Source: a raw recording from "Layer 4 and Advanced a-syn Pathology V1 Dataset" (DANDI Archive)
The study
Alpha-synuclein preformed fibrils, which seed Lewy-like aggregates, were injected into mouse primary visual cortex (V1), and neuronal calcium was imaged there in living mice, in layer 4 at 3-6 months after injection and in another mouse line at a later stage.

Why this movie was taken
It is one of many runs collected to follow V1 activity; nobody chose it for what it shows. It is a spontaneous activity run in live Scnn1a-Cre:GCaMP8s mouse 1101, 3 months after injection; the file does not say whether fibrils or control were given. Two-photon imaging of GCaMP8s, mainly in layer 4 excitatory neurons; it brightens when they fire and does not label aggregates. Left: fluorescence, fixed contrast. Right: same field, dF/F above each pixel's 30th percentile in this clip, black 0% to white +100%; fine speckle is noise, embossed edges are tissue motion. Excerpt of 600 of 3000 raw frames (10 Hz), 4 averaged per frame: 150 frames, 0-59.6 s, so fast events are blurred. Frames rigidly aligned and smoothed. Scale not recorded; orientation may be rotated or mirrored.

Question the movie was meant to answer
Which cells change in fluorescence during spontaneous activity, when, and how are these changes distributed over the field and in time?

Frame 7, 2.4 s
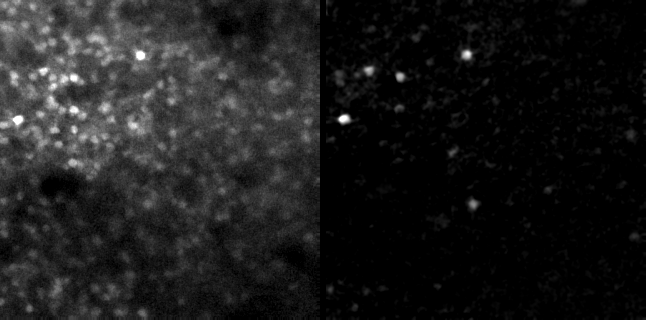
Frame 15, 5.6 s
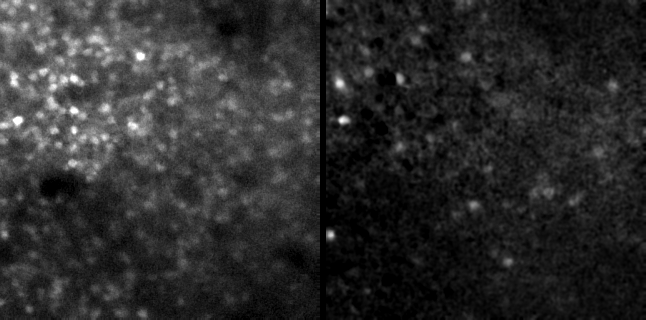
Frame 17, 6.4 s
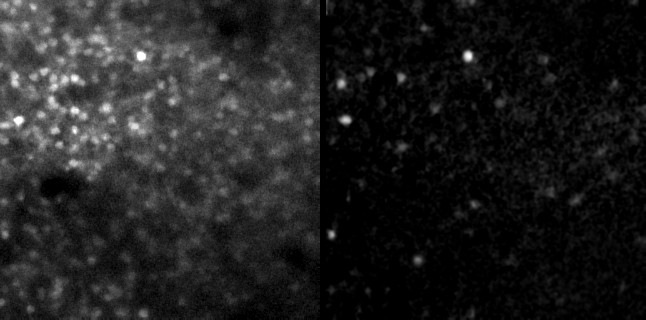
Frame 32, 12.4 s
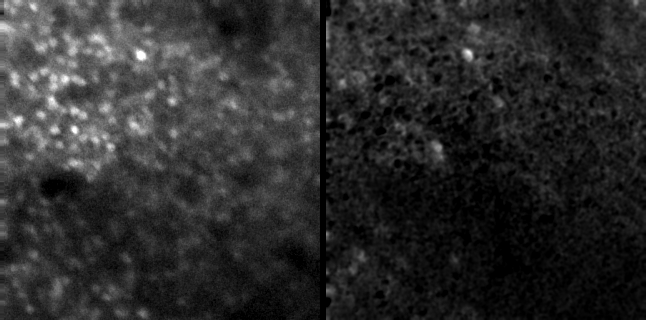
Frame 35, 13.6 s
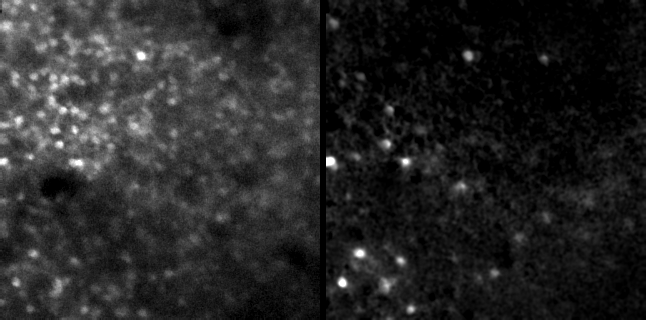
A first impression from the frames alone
Several of the darkest soma-sized holes sit where neurons fire strongly at other times, suggesting slow on/off states. Seen: matching positions across the close-ups, the sustained soma of 0-9 s lies at a dark hole at 18.4 s, is active again at 35.6-38.8 s and is dark again at 47.6 s. The far-edge soma, strong at 2.4-13.6 s, lies at the round hole of 55.6-59.6 s. An upper-crowd soma active at 2.4-3.2, 10.0 and 32-35.6 s lies at the hole of 42.4-49.2 and 56.0 s. The hole at 4.8-11.6 s lies where the larger crowd soma later fires repeatedly. Inference: at least some holes are not ordinary silent cells but neurons dropping below a 30th-percentile baseline that their own long bouts have raised. These cells would then switch between elevated and quiet states over tens of seconds, and dF/F would understate their activity. Matching was by eye, and any pixel must lie below its 30th percentile 30% of the time.

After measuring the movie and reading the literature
Dark holes mark slowly fluctuating active neurons
In this one-minute brain-activity movie, four dark cell-sized spots picked out by eye lie on neurons that are bright at other times, because their calcium signal rises and falls over many seconds around a baseline calculated from their own activity; most such cells vary gradually and do not flip between two states.

What could not be tested comes first: all 3000 raw frames, dwell times, behaviour and treatment were unavailable, and the general on/off claim came out against the reader.

Dark, cell-sized holes in the activity panel look like silent cells. The reader suggested that several are neurons active at other times. All 4 of 4 named somata fit that. In fluorescence, before baseline division, the sustained soma is 0.33 above its own 30th percentile at 0-5.6 s and 0.11 below at 18.4 s; the far-edge soma goes from +0.30 to -0.16; the larger soma is 0.13-0.21 below until a step at 15.2 s. The upper-crowd soma is correctly placed, but at 42-49 s it sits at baseline, and the hole is contrast against brighter surroundings.

Over the field, 43 of 55 brief hole sites lie on somata (random 14%). With somata chosen from anatomy alone, deep slow holes fall on 8/63 active and 2/195 inactive somata (p=0.00026). Most active cells lack one, and in the brightest fifth the difference is not clear (4/23 vs 2/29). Hole depth in one time segment predicts peak in another (rho 0.53, 0.36).

Could processing have made it? The 30th percentile makes holes visible, and a 60-s excerpt makes a long bout raise it. But the swings are in the left panel, and time-shuffled traces give no slow holes. Averaging four frames can merge fast bursts into a smooth rise, not make dips of many seconds. Drift is unlikely because touching cells change oppositely, though my test misses mild defocus.

Slow two-state switching is not supported as a rule. Three named cells with recoverable brightness are graded, and 5 of 70 slow somata look two-peaked, near chance; the same test found 60 of 60 injected two-state signals. The larger soma is too clipped to judge.

The warning that dF/F understates these cells holds: peaks are a median 1.52 times larger from a 5th-percentile floor in hole cells. Deep slow holes are enriched on active somata in 2 of 5 other movies, not in this mouse's second 3-month run (3/83 vs 2/117), and absent in two quieter 6-month clips.

That the swings reflect firing is inferred. Slow single-neuron firing changes tied to arousal are known (PMC6458908), as is dependence on baseline choice (PMC8032960). No source paper was found. What remains is a display caution in layer 4 recordings, not a new neuronal state.

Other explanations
1. By-product of the percentile baseline (certain as a contributor). Every pixel lies below its 30th percentile 30% of the time. It makes the hole visible but does not create the slow swing, which is in the left panel; time-shuffled traces with the same percentile give 0.00 slow holes vs 10.
2. Focus or motion drift (about 7%). For: shifts up to 4 px were aligned away in the source, and several cells change near 14-16 s. Against: residual shift <=0.45 px; quiet-tissue structure 0.97-1.0 correlated across blocks, versus 0.94 for a simulated 1-px shift; some touching cells change oppositely. Unfavourable: the test is nearly blind to mild defocus (1-px blur 0.983 against 0.984 unblurred).
3. Contrast holes: surroundings brighten, cell stays. Correct for the upper-crowd soma at 42-49 s; not for the lows of the 6 cells measured.
4. Brightness bias: dim cells give noisy dF/F and bright cells reveal holes better. Not fully excluded: in the brightest fifth the enrichment is 4/23 vs 2/29.
5. Bleaching or saturation as the cause (<3%): cells recover. Clipping does hide peaks and fake upper states.
6. True two-state switching as the general rule (about 3%); in one or a few cells (about 10%).
7. Fibril-induced abnormal calcium: cannot be tested; treatment unrecorded and aggregates not labelled.

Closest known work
Nearest: PMC6458908 (passages opened), Okun et al. 2019. Same: single cortical neurons change firing over tens of seconds, some opposite to the population, largely tied to arousal; it cites V1 work with positive and negative slow coupling. Differs: electrodes, mouse frontal cortex. Left as new: only that this appears as dark holes in a dF/F view of layer 4 GCaMP8s cells.
PMC8032960 (passages opened). Same: choice of F0 changes calcium results, up to 7-fold in significant signals. Differs: rats self-administering cocaine; holes not described in the passages read.
PMC5766587 (passages opened). Same: anti-correlated groups at slow timescales. Differs: isolated mouse S1 in vitro, electrodes.
PMC8643497 (passages opened). Same: alpha-synuclein seeding and cortical two-photon imaging. Differs: striatal seeding, GCaMP6s; slow fluctuations were removed with a sliding 8th percentile.

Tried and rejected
Against the reading: upper-crowd named holes are contrast; most active somata have no deep slow hole (55/63); 11 of 197 inactive somata have brief holes; no enrichment in the brightest fifth (4/23 vs 2/29) or in the same mouse's other run (3/83 vs 2/117, p=0.65); none in 6-month clips; two-mode test at chance.
Methods dropped: a 3rd-percentile hole detector with 0.17 threshold found one site, replaced by signed per-frame blobs. The first soma list included activity peaks, which could favour active cells; repeated with anatomy only, where the count fell. Recovering clipped brightness from the right panel failed for (79,64), 121/150 frames, and (130,54), 99/150.
Could not be run: analysis of all 3000 raw frames, dwell times, comparison with behaviour, comparison by treatment.

